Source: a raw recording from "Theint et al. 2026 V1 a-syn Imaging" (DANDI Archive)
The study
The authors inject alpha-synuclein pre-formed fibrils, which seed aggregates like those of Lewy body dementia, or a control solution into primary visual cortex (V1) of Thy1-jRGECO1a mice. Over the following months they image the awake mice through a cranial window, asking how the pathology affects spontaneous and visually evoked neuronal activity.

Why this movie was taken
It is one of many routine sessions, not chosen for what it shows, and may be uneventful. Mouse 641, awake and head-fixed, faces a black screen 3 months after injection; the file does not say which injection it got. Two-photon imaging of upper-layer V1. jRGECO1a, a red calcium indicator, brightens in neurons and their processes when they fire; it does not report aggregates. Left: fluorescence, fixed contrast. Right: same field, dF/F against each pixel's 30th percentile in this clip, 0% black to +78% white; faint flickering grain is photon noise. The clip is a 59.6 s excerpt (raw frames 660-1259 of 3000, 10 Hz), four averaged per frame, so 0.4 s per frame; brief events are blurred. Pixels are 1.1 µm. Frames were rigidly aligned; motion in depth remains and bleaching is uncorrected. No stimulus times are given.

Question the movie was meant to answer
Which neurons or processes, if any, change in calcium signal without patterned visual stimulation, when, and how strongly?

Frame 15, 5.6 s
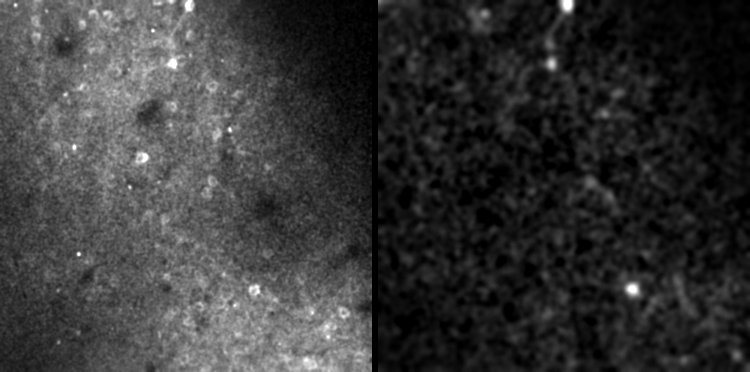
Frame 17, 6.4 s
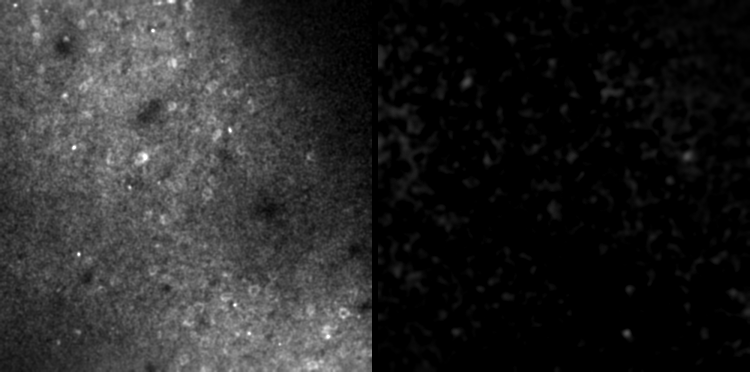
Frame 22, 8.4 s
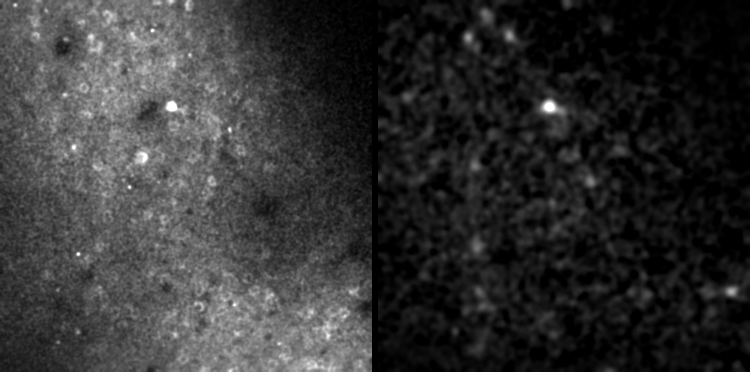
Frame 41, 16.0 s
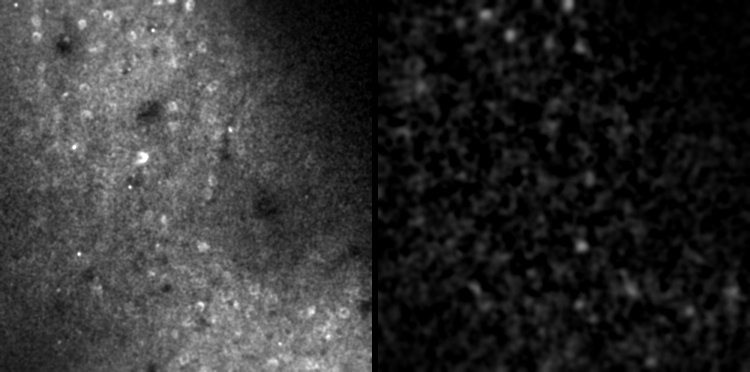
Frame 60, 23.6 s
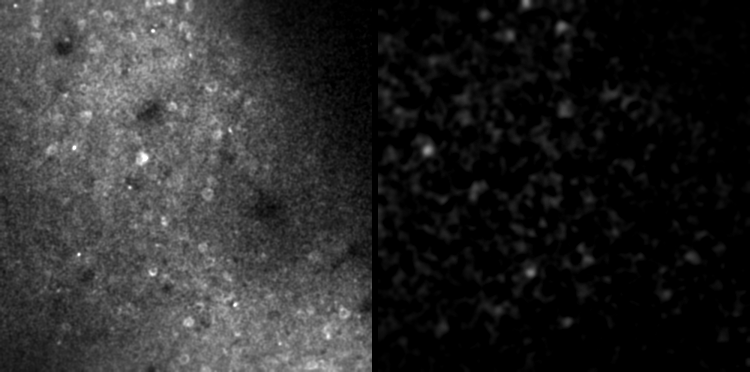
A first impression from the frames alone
Distant neurons repeatedly saturate together. Frames and notes: both cells reach the display limit together at 5.6, 16.4, 40.4 and 51.6 s, with a bottom-edge soma joining at 40.4 and 51.6 s. The lower cell also fires without the top-edge cell (1.6, 49.2 s), and the top-edge cell was strong at 26.4 s without it, so this is not one optical artefact. Known: spontaneous V1 activity contains recurring ensembles. Inference: an ensemble with variable membership, or two cells with similar gain to a shared arousal input.

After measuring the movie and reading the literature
Two distant neurons flash together four times
In one mouse sitting before a black screen, two visual cortex neurons about a third of a millimetre apart brightened in the same 0.4 s frame four times in one minute, most often during short bursts of activity in other cells too, and one minute is too little to tell whether the two are specially linked.

What could not be tested comes first. The rest of the 300 s recording and any running or pupil record were unavailable, and these are what would separate a shared state from an ensemble. The cause is open.

The flashes are real. Cell T at the top edge and cell P, about 320 µm away, share four peaks, out of six T peaks and eight P peaks. Neuropil-corrected rises are at least 66% in T and 87% in P; display clipping makes these lower bounds. Residual shifts are below half a pixel and vessels keep their contrast, although the 40.4 s event lies beside the worst depth-motion frame. Each cell also fires without the other.

Could processing have made it? Averaging four raw frames means 'together' is only within 0.4 s. Smoothing of a few pixels cannot link cells 290 pixels apart, and a per-pixel baseline cannot couple them. How the 60 s excerpt was chosen is not stated; a lively minute would raise coincidences.

Is the pair special? The tests disagree. Keeping each cell's total and each frame's count, 0.69 coincidences are expected (p 0.0007), but the best of 2,485 pairs reaches four in 8.9% of swaps, or 3% and 0.3% for distant pairs at two thresholds. Timing is sharper than slow co-modulation: shifting T's peaks by up to 0.8 s gives p 0.0016. Matching for population level gives p 0.024. On the other side, three of the four events come with 5, 11 and 6 other cells peaking, the fourth with only one; and correlation after removing the population mean falls from 0.485 to 0.20 without the four events.

One result goes against my first reading. I had ranked T 11th of 71 for coupling to the population; without the shared events it is 37th, and T is active in only 3 of the 15 busiest frames. I therefore give brief many-cell bursts without pair-specific coupling about 50%, an ensemble about 37%, chance 8% and artefact 5%.

The same field under gratings shows one shared peak and residual correlation 0.17. None of the five other movies has a distant pair with four shared peaks, and the 2-month field could not be matched.

Recurring spontaneous coactive groups with changing members in awake mouse visual cortex are described in PMC8376248; only this pair is left as new. The source paper could not be read. One mouse of unknown treatment allows no statement about synuclein.

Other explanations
Recurring ensemble with variable membership, coupled beyond the shared signal: about 37%. For: swap null p 0.0007 for the pair, three pairs at 4 or more against 0.09 expected, sharp timing, two further cells in 3 of 4 events (x359,y355 and x54,y129). Against: pair picked after looking (familywise 0.089 over all pairs; 0.03 and 0.003 for distant pairs), partial r 0.20 without the events, weak in gratings, though gratings drive T alone and do not refute a spontaneous-only ensemble. The deciding test, the other 2,400 raw frames, could not be run.
Chance selection of an extreme pair: about 8%. For: familywise 0.089. Against: the excess of several pairs.
Depth motion, edge or display artefact: about 5%. For: frame 101-102 similarity dip, T cut by the top edge, T's constant neighbours slightly lower at 40.4 s (0.94). Against: stable landmarks, each cell fires without the other.
Fibril-induced synchrony: untestable, treatment unknown.

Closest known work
PMC8376248 (opened, passages), nearest: coactive layer 2/3 neurons in awake mouse visual cortex during spontaneous activity, above shuffled data, with stable and transient ensembles and members that stay or drop out; locomotion measured. Same: recurring spontaneous coactivity with changing members. Differs: GCaMP6, blue screen, many sessions. Left as new: only this particular pair in this mouse.
PMC8643497 (opened, passages): fibril-seeded mice, somatosensory cortex, pairwise correlation higher during whisking but not when stationary. Differs: area, striatal injection, group comparison; this mouse's treatment is unknown.
PMC5519560 (abstract only): neuropil modulation coherent across mouse V1.
PMC7224697 (abstract only): neurons differ in population coupling.

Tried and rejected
My earlier argument that T and P are both strongly population-coupled: circular for T, withdrawn. Slow shared drift: rejected by the jitter test. Drift, duplicate frames, edge brightening (the top strip without the cell is 3 to 13% up in the shared frames). Depth motion, first with misplaced landmarks (landmark values discarded), then corrected. Local neuropil: subtracted, effect stays. Lag: zero-lag peak, but 0.4 s frames cannot order the cells. Same field at 2 months: registration failed (0.08). Mice 899, 595, 594: no distant pair with 3 or more shared peaks; 899 and 595 have only 26 and 37 active cells at z>4, so they test it weakly. Not possible: remaining 2,400 raw frames, behaviour, later months.

